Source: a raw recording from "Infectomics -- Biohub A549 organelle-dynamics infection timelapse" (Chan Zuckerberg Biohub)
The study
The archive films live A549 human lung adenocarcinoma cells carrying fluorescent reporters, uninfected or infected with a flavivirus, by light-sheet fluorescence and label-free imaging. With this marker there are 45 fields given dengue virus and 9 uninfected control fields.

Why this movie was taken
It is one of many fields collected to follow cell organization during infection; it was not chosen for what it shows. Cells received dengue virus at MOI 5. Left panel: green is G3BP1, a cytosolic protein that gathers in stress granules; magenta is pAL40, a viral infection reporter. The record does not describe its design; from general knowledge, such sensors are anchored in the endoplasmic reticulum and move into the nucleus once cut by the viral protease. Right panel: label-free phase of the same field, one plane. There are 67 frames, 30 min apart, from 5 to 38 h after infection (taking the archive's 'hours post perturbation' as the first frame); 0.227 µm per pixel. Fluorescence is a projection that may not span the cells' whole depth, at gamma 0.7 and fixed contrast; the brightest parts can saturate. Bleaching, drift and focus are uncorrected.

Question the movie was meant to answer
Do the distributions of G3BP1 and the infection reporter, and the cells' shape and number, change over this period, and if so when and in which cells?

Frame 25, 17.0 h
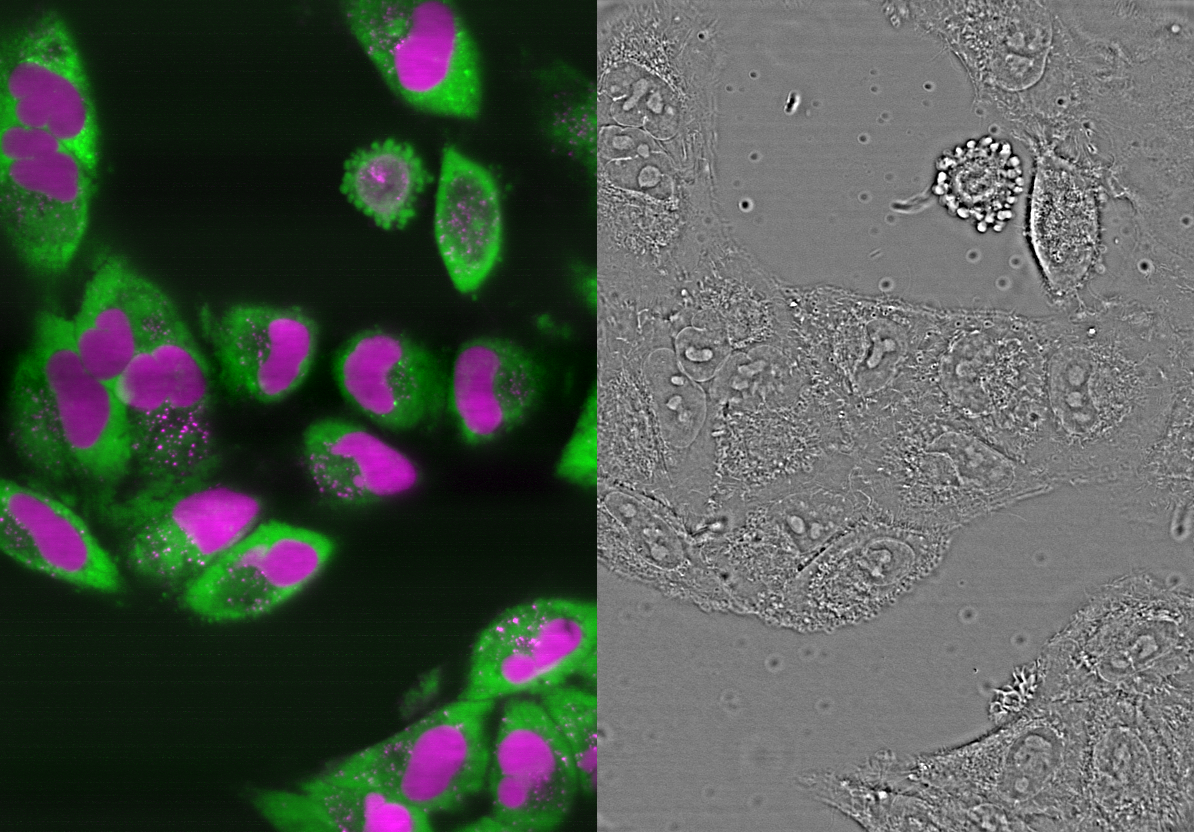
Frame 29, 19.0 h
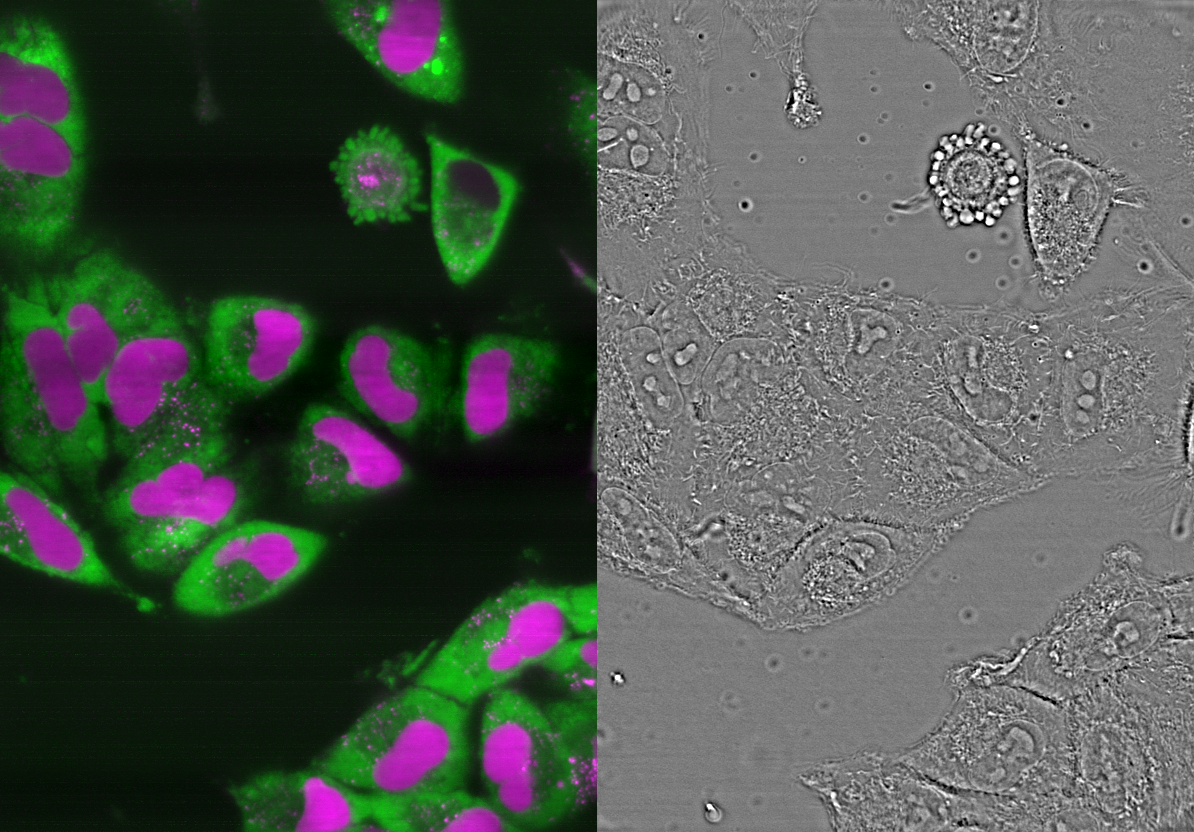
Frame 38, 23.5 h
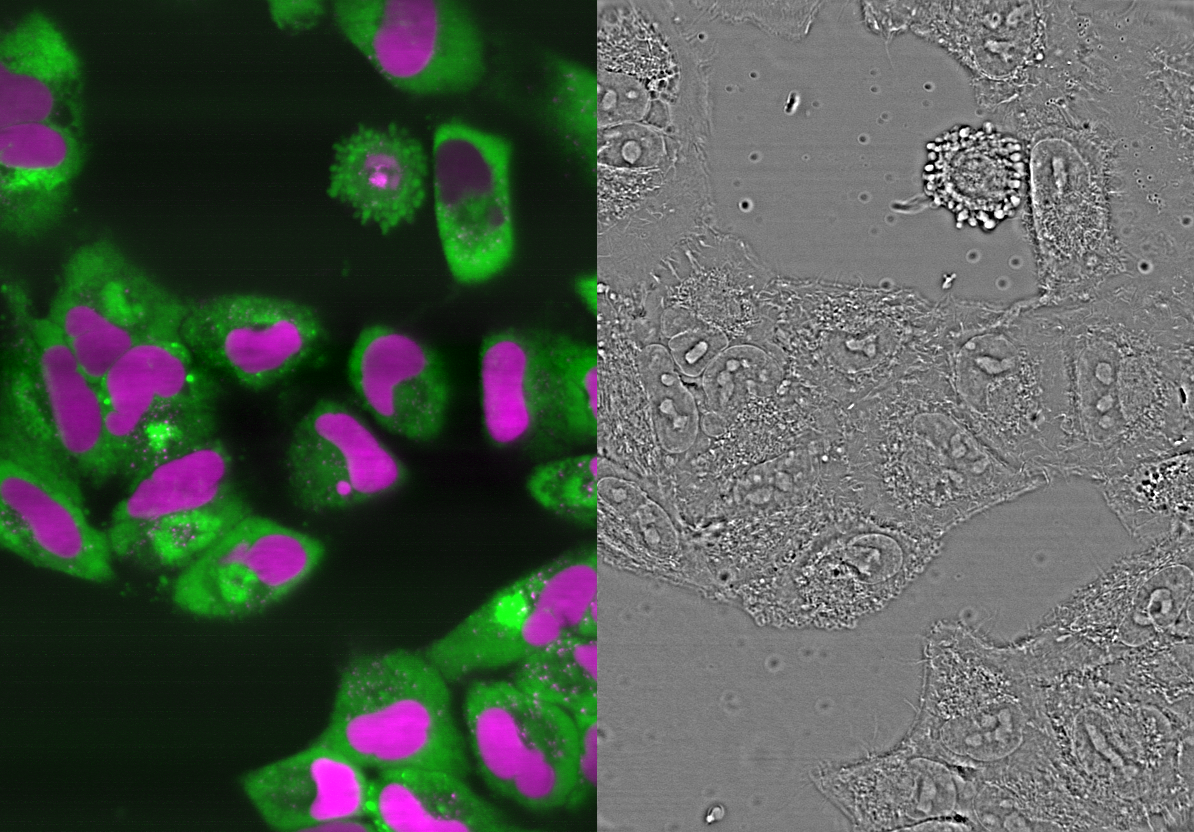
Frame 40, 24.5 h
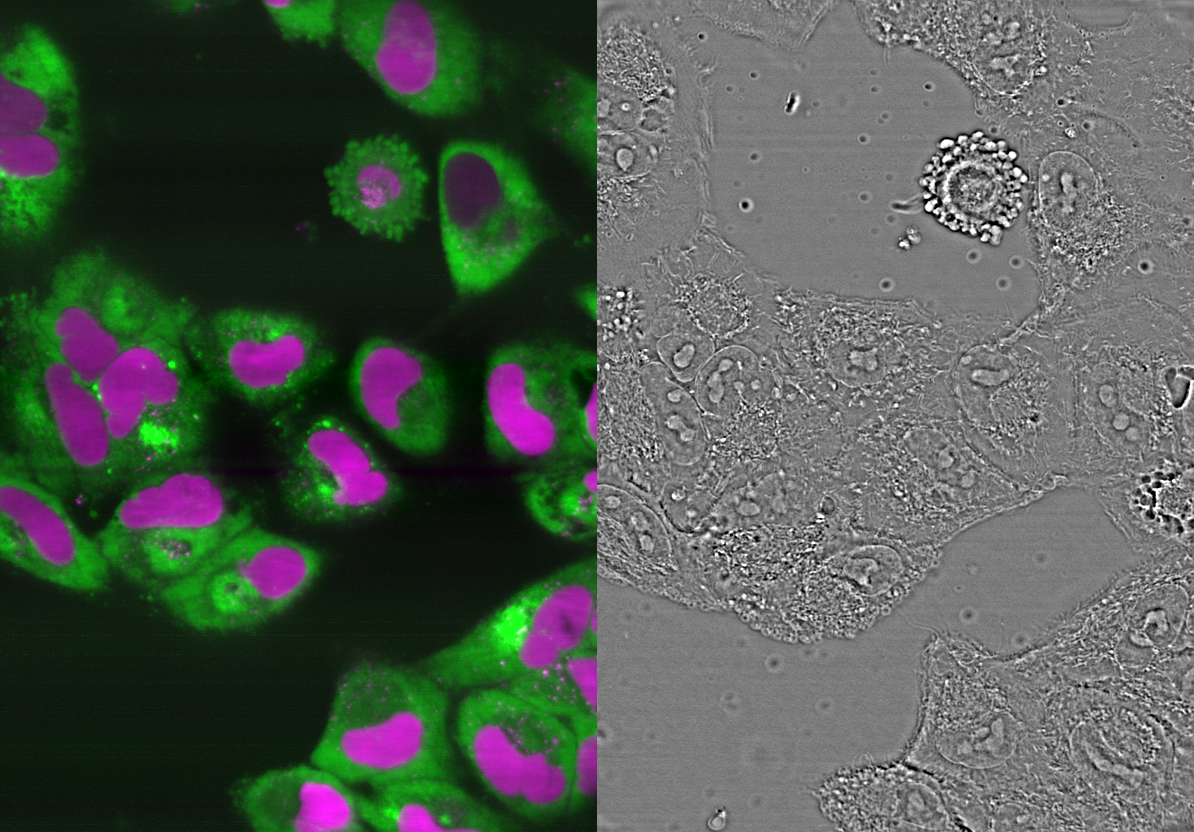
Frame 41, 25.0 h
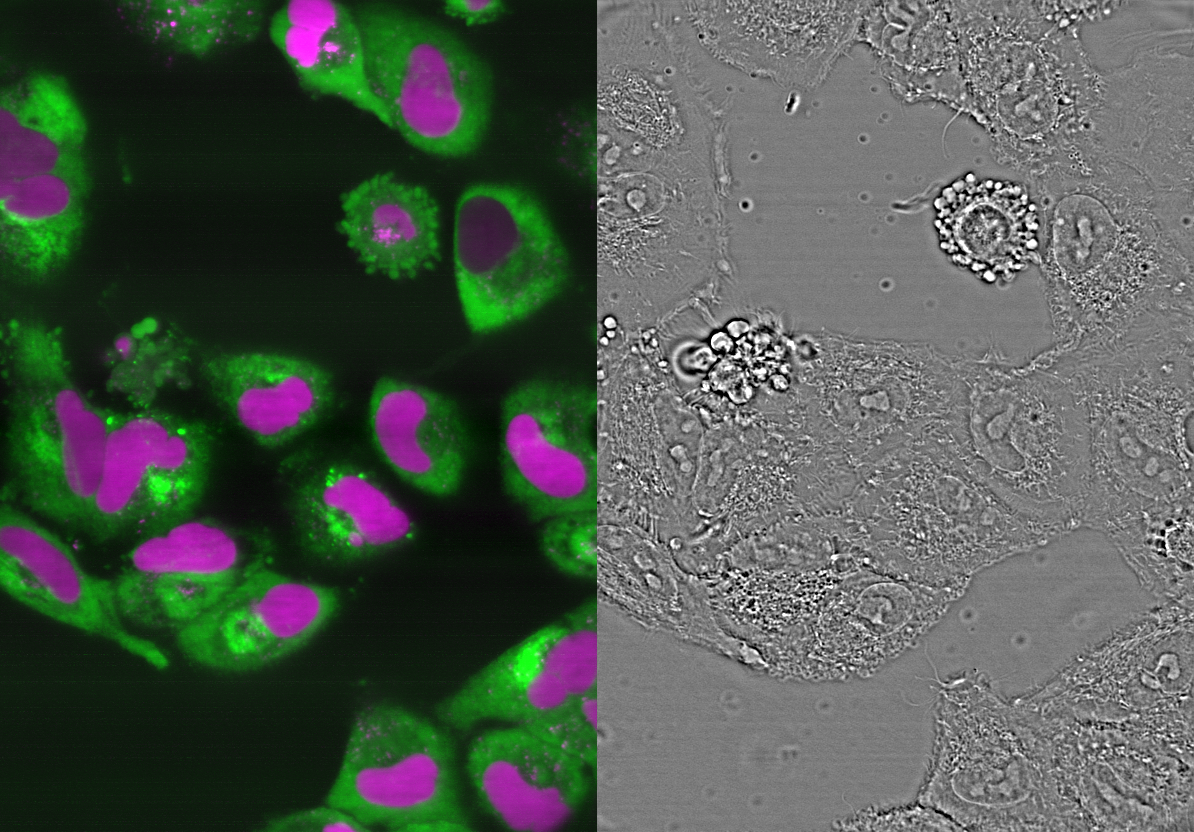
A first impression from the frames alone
A round G3BP1-poor zone appears before G3BP1 gathers around it. In the uppermost cluster cell a small round zone with little G3BP1 and a few faint reporter puncta is visible at 20.0 h, gains a brighter rim at 21.0-21.5 h, and becomes a bright G3BP1 ring by 22.5 h, then a fading patch. Thus an excluding structure may come first and G3BP1 assemble at its border, unlike granules nucleating freely in cytoplasm. The cell beside the lower-edge cell also carries a G3BP1 ring around reporter puncta from about 21 h. Candidates are a viral replication or convoluted-membrane compartment, a Golgi/centrosome area, or clustered lysosomes. Dengue RNA is known to bind G3BP1 in other work, so recruitment to viral RNA is possible.

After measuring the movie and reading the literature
G3BP1 forms a ring beside dengue-infected nuclei
In some dengue-infected cells the protein G3BP1 gathers in a doughnut beside the nucleus, but in none of six cells examined did a small empty spot clearly come before G3BP1 gathered around its edge, and published work already describes doughnut-shaped dengue and Zika factories at this place.

What the ring is made of could not be tested, because these movies carry no viral, ER or centrosome marker, and the detectors I built did not separate infected from control movies.

The ring itself is seen. In the uppermost cluster cell a round spot holding reporter puncta appears beside the nucleus at about 19-20 h, becomes a bright G3BP1 ring 3-4 um in radius at 22-22.5 h, and fades before the cell dies at 25 h. Judged on contrast and rim together, the site is unremarkable at f24 and f28 but beats all 60 random points at f29, f31 and f34; on contrast alone it is not extreme.

The claimed sequence is not supported: 0 of 6 cells timed show a small zone clearly preceding any rim. In the claimed cell the rim is already 1.37 times the far cytoplasm when the spot first stands out, and the spot is about as bright as that cytoplasm (0.87-1.23), so it looks like the unfilled centre of a weak ring. In the second cell cited, a filled patch precedes the hole by about 2-3 h. A B2 cell looks the same by eye, though its state before f41 is unseen. The lower-edge cell partly favours the reader: a broad poor area comes first, but G3BP1 then gathers inside it. The right cluster cell gives two hollow readings before a solid patch, and an A3 cell shows faint rim and core together.

Rings occurred in 2 of 3 other infected movies, one weakly, and in no inspected hit from 2 uninfected movies. Dim juxtanuclear areas without rings do occur in uninfected cells by eye.

Projection is unlikely to invent a persistent bright rim, but it could produce the order: a ring seen edge-on looks like a patch, and turning looks like hollowing.

The likeliest account, inferred, is G3BP1 on the toroidal viroplasm, known in Zika and dengue serotype 2 with a centrosomal core in Zika (PMC8699624). Dengue replicates in perinuclear ER compartments (PMC10754076), and G3BP1 colocalizes with Zika dsRNA (PMC6613768). Against it, that dengue torus was reported at 48 h, and the cell-1 ring is short-lived. Exclusion by Golgi or centrosome, and stress-granule condensation, remain open.

The record reports none of this. What remains as new is G3BP1 ring timing in live dengue-infected cells, with patch-to-ring in 2 of 6. Staining ring-stage cells for dsRNA, NS3, an ER marker and gamma-tubulin, with full z-stacks, would decide.

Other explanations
(a) A pre-existing centrosome, Golgi or lysosome area excludes G3BP1 while it condenses around (about 20%). For: puncta in the core; uninfected cells also show dim juxtanuclear areas by eye (not measured). Against: cell 2 has a filled patch before the hole.
(b) A G3BP1-excluding viral compartment with assembly at its border, the reader's form (about 10%). For: poor area first in the lower-edge cell; G3BP1 exclusion from the SARS-CoV-2 replication organelle (PMC10830107). Against: G3BP1 there fills the area; in cell 1 rim and core arise together.
(c) Thinning, projection or vacuole (about 5% for the ring itself). Against: it persists over about 10 frames with an absolutely brighter rim and puncta inside. For the ORDER of events projection is a serious rival: a torus seen edge-on, or G3BP1 above or below the core, would look like a filled patch, and turning would look like hollowing. This cannot be tested on a projection.
(d) Ordinary stress granules packed by the nucleus (about 5%): plausible for the right cluster cell's patch.

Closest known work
Nearest: PMC8699624 (opened, passages): Zika and dengue serotype 2 toroidal viroplasms beside the nucleus, centrosome needed for the core, spherical forms too. Same: shape, place, core, solid and toroidal forms. Differs: fixed SNB19 cells, dengue at 48 h, and no G3BP1 in the passages read. What is left as new is G3BP1 ring timing in live dengue-infected cells.
PMC10754076 (opened, passages): live Zika ER clusters converge into a perinuclear compartment; dengue also forms one. No G3BP1 in the passages read.
PMC6613768 (opened, passages): G3BP1 colocalizes with Zika dsRNA; fixed Huh7, no dynamics.
PMC9640912 (opened, passages): live dengue protease reporter with perinuclear ER expansion; no G3BP1 in the passages read.
PMC10830107 (opened, passages): G3BP1 condenses viral RNA; excluded from the SARS-CoV-2 organelle.
PMC13497286 (opened, passages): live G3BP1 granules with MHV and SFV, not dengue.
PMC4081823 (search result only): dengue non-coding RNA targets G3BP1.

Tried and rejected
Ring detectors, loose and strict: most hits are seams, granules and debris, and counts overlap between infected and control (loose: 124, 198, 164, 100 infected against 167, 106 control; strict: 32, 42, 32, 25 against 27, 20). They do not separate the groups, so absence in controls rests on the eye. Puncta compaction: no clear change. Puncta-centred profiles: centres jumped and the script stopped. First cell-2 series failed on masking; the repeat has an impure reference, so only core/ring is relied on. Upper-left cell: irregular gaps, order unclear, not counted among the six.

